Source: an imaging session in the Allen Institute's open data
# Inhibitory cells that warm up: somatostatin neurons in the visual cortex of a running mouse

A new picture usually gets the largest response from visual cortex, and repeating it gets less. Six of the eleven somatostatin-expressing (Sst) inhibitory neurons recorded here did otherwise. They answered a well-known picture weakly when it first appeared and about twice as strongly two or three flashes later. When a film began after five minutes of blank screen, the group nearly missed a scene that drove it hard on all nine later showings.

These cells were also demanding in other ways. They needed the right picture, they worked far better while the mouse ran, and several depended on where the eye was pointing. Their activity therefore looks less like a steady blanket than like something earned by strong, continuing input. All measurements below come from one session in one mouse.

## The cells and the experiment

Other work has established the outline of the circuit. Sst cells collect excitation from nearby pyramidal neurons and return inhibition mainly to their dendrites. The synapses that excite Sst cells facilitate, growing stronger during a train of spikes, so this inhibition arrives late (Stachniak et al., 2023, Journal of Neuroscience). Sst cells and a second inhibitory class, the VIP cells, suppress each other. In visual cortex, Sst cells favour high contrast and VIP cells low contrast (Millman et al., 2020, eLife).

The cells here lay 275 micrometres deep in primary visual cortex, probably in lower layer 2/3, of a five-month-old male. They expressed the calcium indicator GCaMP6f and were imaged in a single plane at 31 frames per second. A "response" below is the rise in fluorescence 0.1 to 0.5 seconds after a picture appears, with the surrounding signal removed. It is given as a percentage of a resting level that includes much background, so it understates the true change, more in some cells than in others.

The mouse had been trained to lick for water when a repeating photograph changed, and had met the same eight photographs in 30 earlier sessions. On this day it only watched, without reward. For an hour, pictures flashed for a quarter of a second, with half a second of grey between them. The picture changed 355 times, typically after about twelve flashes, and 215 flashes were omitted. Five minutes of grey screen came before and after this hour. The session ended with ten passes of a 30-second film.

The mouse was far from idle. It ran for 78% of the picture hour, typically at 29 cm/s.

## 1. The cells are quiet on grey and particular about pictures

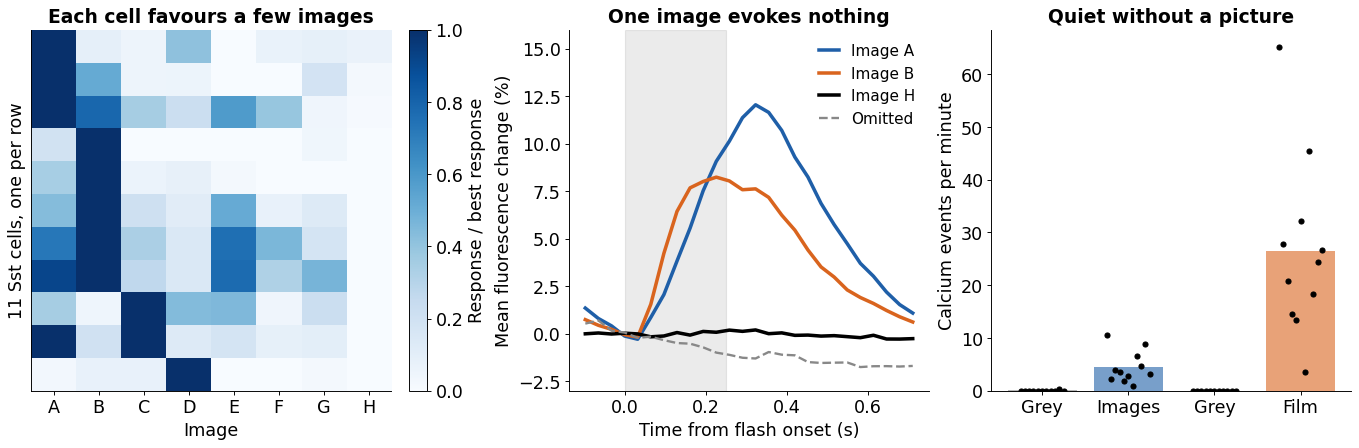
The cells produced 4.5 detectable calcium events per cell per minute during the pictures and 27 during the film. In ten minutes of steady grey screen, all eleven together produced two events. Yet the mouse ran through 98% of the first grey period and 59% of the second. Isolated spikes or a low steady firing rate could escape the indicator, so this shows an absence of bursts and does not prove silence.

Every cell distinguished among the pictures, which are lettered here from A, the strongest for the group, to H, the weakest. Only one to three of the eight gave a cell more than half its best response. Best responses ranged from 3% to 27%. Preferences held between the two half-hours, with correlations of at least 0.85. The eleven cells were enough to identify the picture on 63% of held-out flashes, against 12.5% by chance.

The preferences were lopsided. Eight cells favoured A or B. Picture A drew 928 events in 595 flashes, whereas H drew four in 588. For this group of neurons, a long-familiar photograph could be as ineffective as no picture at all.

Responses to the best picture reached half their height 0.10 to 0.19 seconds after onset. A few cells also gave a small rise just after A or B disappeared, but no cell responded to omissions. VIP cells, by contrast, are known to ramp up when a familiar picture is omitted (Garrett et al., 2020, eLife).

The likely explanation is that these neighbours draw on overlapping pools of pyramidal cells, all viewing the same part of the screen, and burst only when that pool is strongly active. Picture H may simply have little contrast at that spot. The pictures were not available to check this.

## 2. Repetition strengthens the response

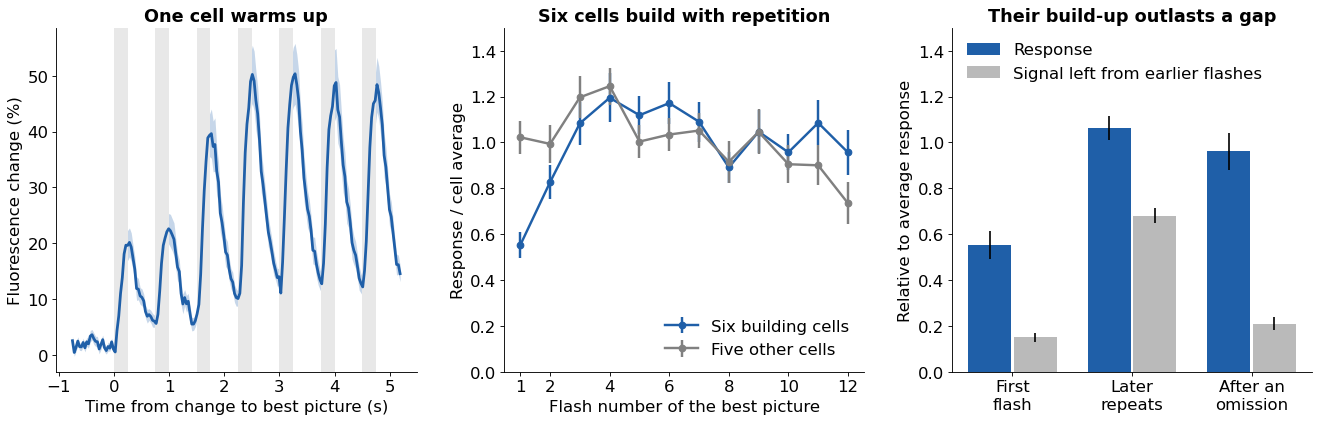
Across all cells and pictures, the third to fifth flashes after a change evoked 1.46 times the response to the first (95% interval, 1.31 to 1.64). In six cells the growth for the best picture was individually reliable, between 1.4-fold and 2.6-fold. Cells picked for this property on half the trials also showed it on the other half. The group average peaked at the third or fourth flash, about two seconds after the change, and then lost most of its gain: flashes nine to twelve evoked only about 1.2 times the first response. The six building cells held on to theirs, at 1.8 times for their best picture.

Four cells showed no reliable growth. One went the other way and responded about 1.4 times more to the first flash, although fading signal from earlier flashes exaggerates that difference. The picture mattered too. The group's response grew for each of the four strongest pictures, but for E it fell by a third.

Behaviour is a serious rival explanation, because the mouse often slowed after a change and slowing weakens these cells. It accounts for part of the effect. When the mouse ran straight through a change, the group's growth was about 1.2-fold. On the ten changes to picture B during which it kept running, two of the three building cells that preferred B lost nearly all their growth. But the three that preferred A or D still grew 1.6-fold to 2.4-fold during continued running. With speed, pupil size, eye position and time in the session all taken into account, the six cells grew 1.4-fold to 2.8-fold.

The growth was not contamination from surrounding tissue. Averaged over pictures, the response of that diffuse signal, presumably from Sst dendrites and axons, actually fell by 10% to 17% over the same flashes. This is also a warning that the bright cell bodies may not speak for every Sst cell nearby.

Related behaviour is known. In layer 4, the stronger Sst response to a familiar grating develops over the first seconds of viewing (Hayden et al., 2021, Journal of Neuroscience). During ten seconds of high-contrast stimulation, 32% of Sst cells grew more active and the remainder declined (Heintz et al., 2022, Nature Communications). The present cells show that growth can accumulate across brief flashes separated by blanks. Facilitating input synapses are a plausible cause. A brief suppression by VIP cells at each change could produce the same pattern, and neither was measured.

## 3. The warmed state survives a gap and may partly pass between pictures

An omitted flash lengthens the blank from 0.5 to 1.25 seconds. This did not reset the building cells as a group. Their next response was 1.7 times their response to a first flash (interval, 1.3 to 2.3). It was close to that of an ordinary repeat, or about 30% smaller once the fading signal beneath ordinary repeats is allowed for.

This matters because calcium left from one flash can make the indicator more sensitive to the next, mimicking growth. During the gap, the leftover signal fell by about 70%, nearly to its level before a first flash, yet much of the enhancement remained. One observation points the other way. Three of the six cells showed almost no enhancement on ordinary repeats that happened to start from a low signal. The indicator may therefore contribute some of the effect.

One picture also seemed to prepare a cell for another. Nine cells had at least one other picture that drove them a third as well as their best, or better. When the best picture followed such a picture, its first flash evoked 93% of the response to flashes three to five. After an ineffective picture it evoked 64%. Seven of the nine cells shifted in this direction, and a difference of 28 percentage points remained after allowing for running and time. But only four of the nine were building cells, and in them the transfer was partial, 72% against 46%. That difference rests on 6 to 13 changes per cell and was not reliable once eye position was allowed for.

The state was short-lived. When a cell's best picture returned after about ten seconds of another, there was no head start.

These cells thus seem to retain something of their recent drive for at least a second, perhaps whichever picture supplied it. A lingering change within the Sst cell, or at synapses shared by both pictures, would do this. If so, a weak Sst response to a change need not involve any comparison between an expected picture and the actual one. The new picture would simply recruit cells that have not yet warmed up. The incomplete transfer leaves room for an active suppression at each change as well.

## 4. Running multiplies the response, and stopping cuts it quickly

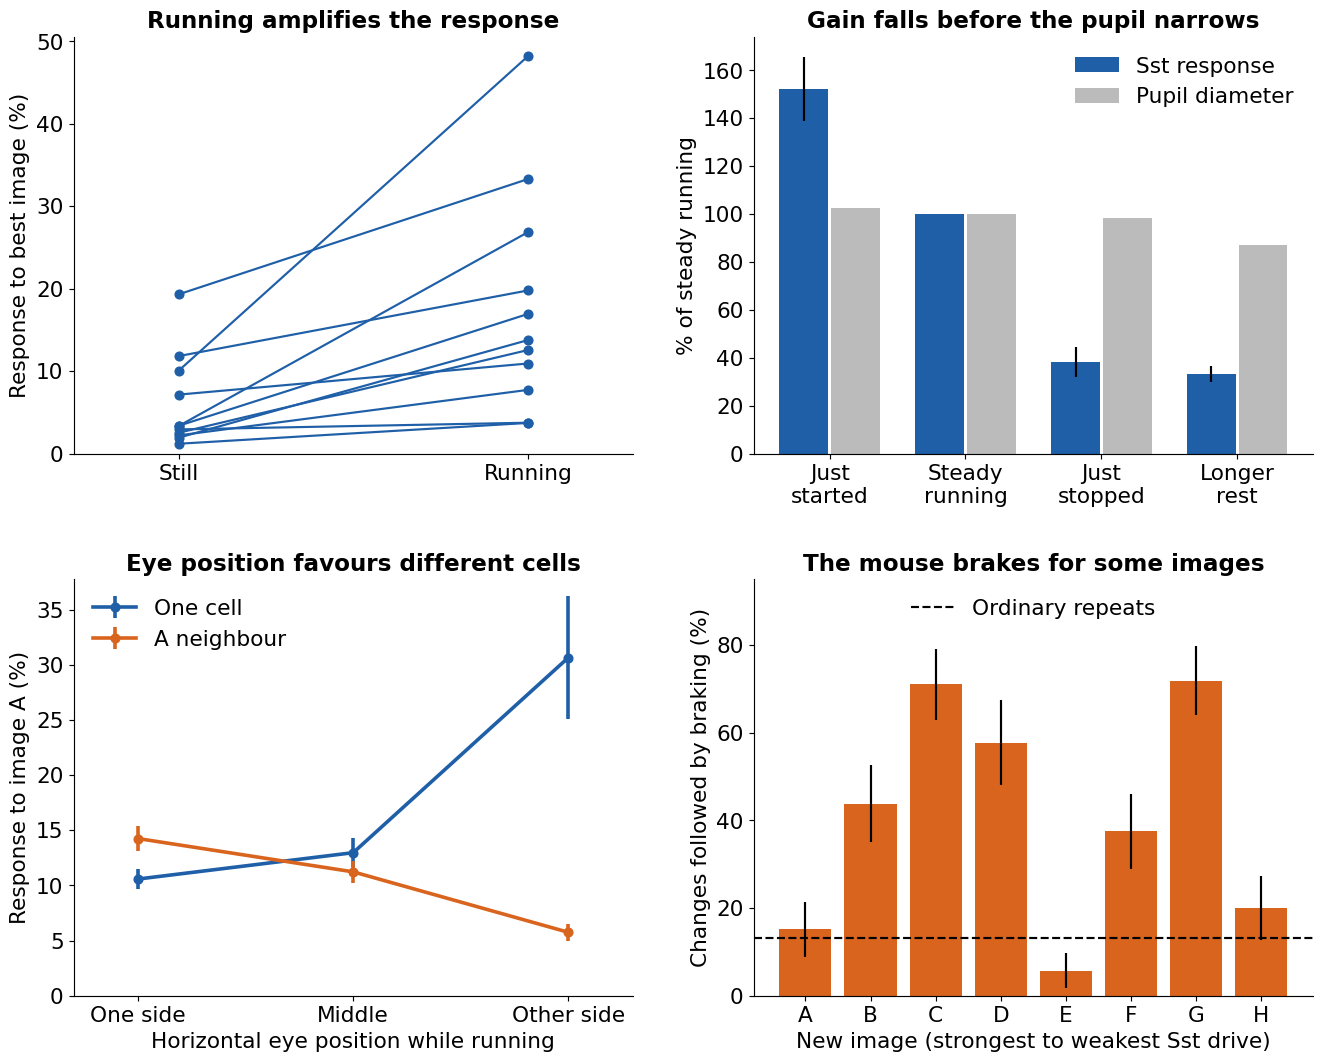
In the second half-hour, when the mouse alternated between running and resting, all eleven cells responded more to their best picture during running. The median gain was 3.5-fold, with a range from 1.3 to 8.1. In ten cells the link with speed exceeded what chance alignment produced. The effect persisted after allowing for pupil size, eye position, brain movement and time. Single flashes could be identified from the group on 68% of running trials and 45% of still ones.

Running amplified visual drive while supplying little or no drive of its own. On the later grey screen it changed fluorescence by 2% or less, and it did not make picture H effective.

The gain followed the legs more closely than the pupil. Within about two seconds of a stop, responses had fallen to 38% of their size in steady running, or about half once the fading signal beneath them is allowed for. The pupil still had 98% of its running diameter. Longer rest narrowed the pupil to 87% but lowered responses little further, to about a third in a typical cell. Just after a run began, responses overshot to 152%. Slow arousal, as the pupil reports it, is a poor explanation for these swings, although a faster arousal signal remains possible.

A simple version of the VIP circuit predicts that running should suppress Sst cells. These results instead agree with studies in which running enhanced them during visual stimulation (Pakan et al., 2016, eLife; Dipoppa et al., 2018, Neuron). The latter study also found increased activity on a grey screen, which was not evident here.

The cells most amplified by running also tended to grow most with repetition, with a rank correlation of 0.73 across eleven cells, or about 0.6 after allowing for behaviour such as slowing at changes. One guess covers both effects: these cells sit near their threshold for bursting, where a modest increase in excitation yields a large increase in output. An indicator that brightens disproportionately with stronger firing would also magnify both.

## 5. Eye position changes which cell responds

Even during running, the same picture did not always recruit the same cells. In six of the eleven, the response depended clearly on horizontal eye position within a single series of repeats, which excludes slow drift. Two more cells showed weaker evidence.

The effects had opposite signs. As the pupil moved sideways by about a tenth of its own diameter, one cell's response to picture A rose from 11% to 31%. A neighbour about 70 micrometres away, one of the two weaker cases, fell from 14% to 6%. Running speed was almost identical at the two eye positions, 29 and 30 cm/s.

The effect could also depend on the picture. Another cell lost 44% of its response to C with a similar shift, but only 13%, within the noise, of its response to A. A movement artefact that dimmed the cell should have affected both alike.

The probable mechanism is ordinary receptive-field geometry: moving the eye slides a different part of the photograph onto each cell's inputs. Receptive fields were not mapped, so this is an inference. It would mean that these Sst cells retain considerable spatial detail despite pooling their inputs, and that some of their apparent trial-to-trial noise is a faithful report of a shifted retinal image.

## 6. The unrewarded mouse still brakes for some changes

Although nothing could be earned, the running mouse at least halved its speed after 39% of 251 changes, compared with 13% of ordinary repeats. Slowing began about 0.2 seconds after the new picture appeared.

Braking depended strongly on which picture arrived. It followed 72% of changes to G and 71% of changes to C, but only 15% of changes to A and 6% of changes to E. It also faded. For the five most effective pictures, braking fell from 70% of changes in the first quarter-hour to 21% in the last, close to the rate for repeats by then.

The strength of the Sst response did not predict which pictures stopped the mouse (rank correlation −0.10), though eight pictures could reveal only a strong link. Picture G barely moved these cells and was among the best at stopping the animal. Braking may be a remnant of the trained habit of stopping to lick, which wanes without reward, or an orienting reaction that habituates. In either case, it probably feeds back on the cortex: a mouse that brakes meets the next flash with a lower Sst gain.

## 7. The film recruits a chorus, after a slow start

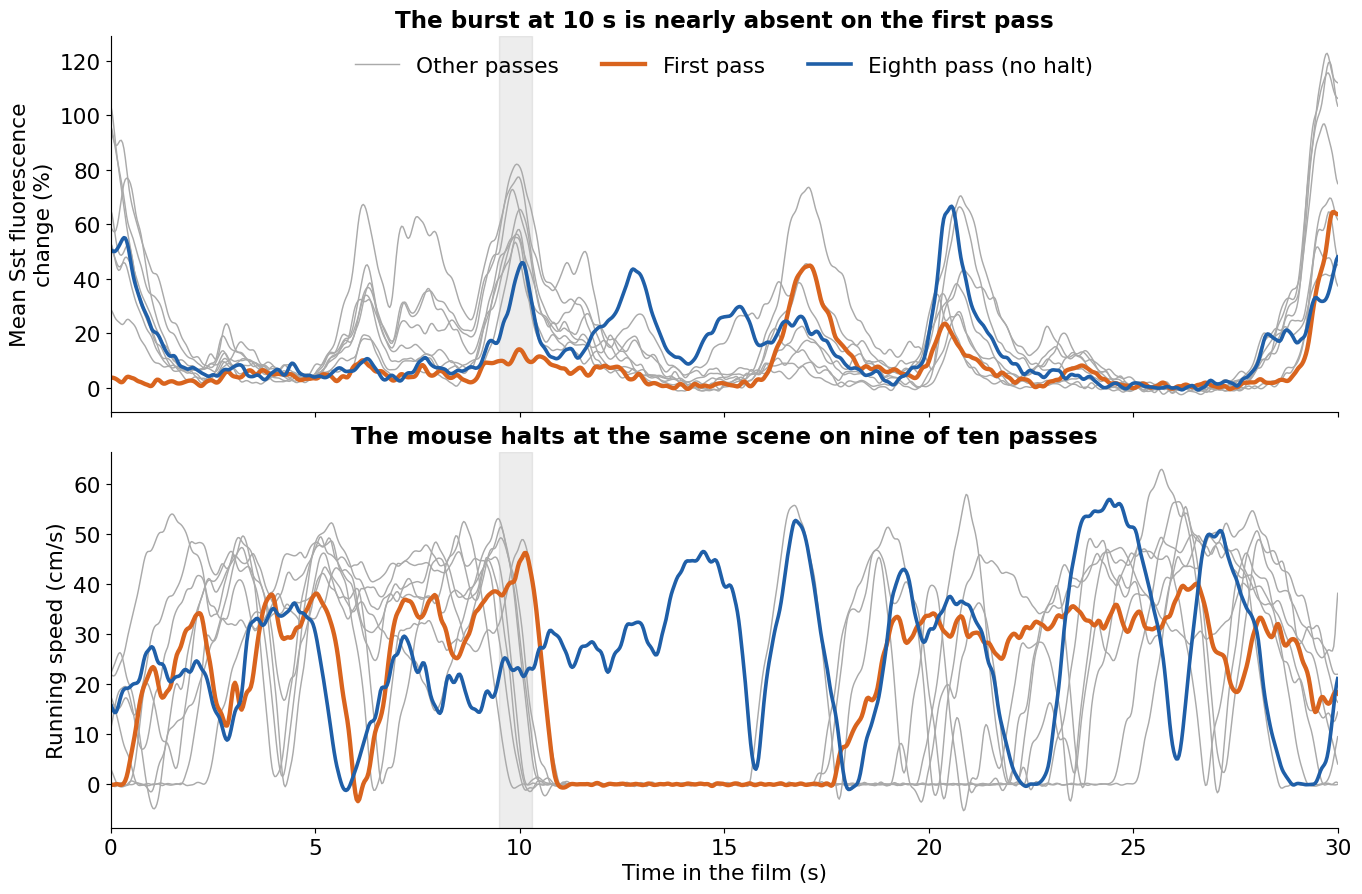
The film gave the largest signals. A typical cell's peak was 2.3 times its peak for its best photograph during running late in the hour, although calcium has longer to accumulate during a scene than during a flash. Activity came in a few shared bursts, and each cell's pattern repeated well, with correlations of 0.71 to 0.97 between averages of alternate passes. In the final second, ten of eleven cells exceeded half their own peak, despite their different picture preferences. A few seconds earlier the group was flat, although the mouse was running at 37 cm/s.

The first pass was different. A scene ten seconds into the film raised the group's fluorescence by 35% to 74% on passes two to ten, but by only 11% on the first. Ten of the eleven cells gave their smallest response on that pass. The mouse was running at 40 cm/s at the time, and its pupil size and eye position were within the range of the later passes. By 17 seconds, the first pass had reached the usual range.

This resembles a slower version of the warm-up seen with flashes. Five minutes of grey may leave the circuit in a state that favours VIP cells, from which Sst cells take many seconds to emerge. But this was also the day's first sight of the film, and Sst cells are known to respond less to unfamiliar stimuli (Hayden et al., 2021). Both explanations are guesses, and the transition occurred only once.

The same scene also stopped the mouse. On nine of ten passes it halted between 9.7 and 10.9 seconds and stayed still for 5 to 14 seconds. It began no other halt of three seconds or more during the film. Burst and halt nevertheless came apart. On the first pass the mouse halted with almost no burst, and on the eighth the cells burst while it ran on. The scene probably triggers the two separately.

## What this suggests about the circuit

Eleven cells cannot give population proportions, and cells that never became active were probably missed. Slow changes are especially uncertain. Responses grew over the hour in nine cells and shrank by more than half in one. But resting brightness also changed, by factors of 0.6 to 2.8 in different cells, which suggests a drifting focal plane, and the pupil widened by a third. Those trends should not be read as learning.

The faster effects support a more definite picture. These Sst cells burst most when suitable visual structure falls on their inputs, when the animal is moving and, for about half of them, when they have been driven in the preceding seconds. If their output follows their calcium, inhibition of pyramidal dendrites should often be light at the start of a new scene and heaviest about two seconds later, with only some cells sustaining the increase. That would give new input a brief period of freer access to the cortex. Testing the idea requires recording the pyramidal cells as well.

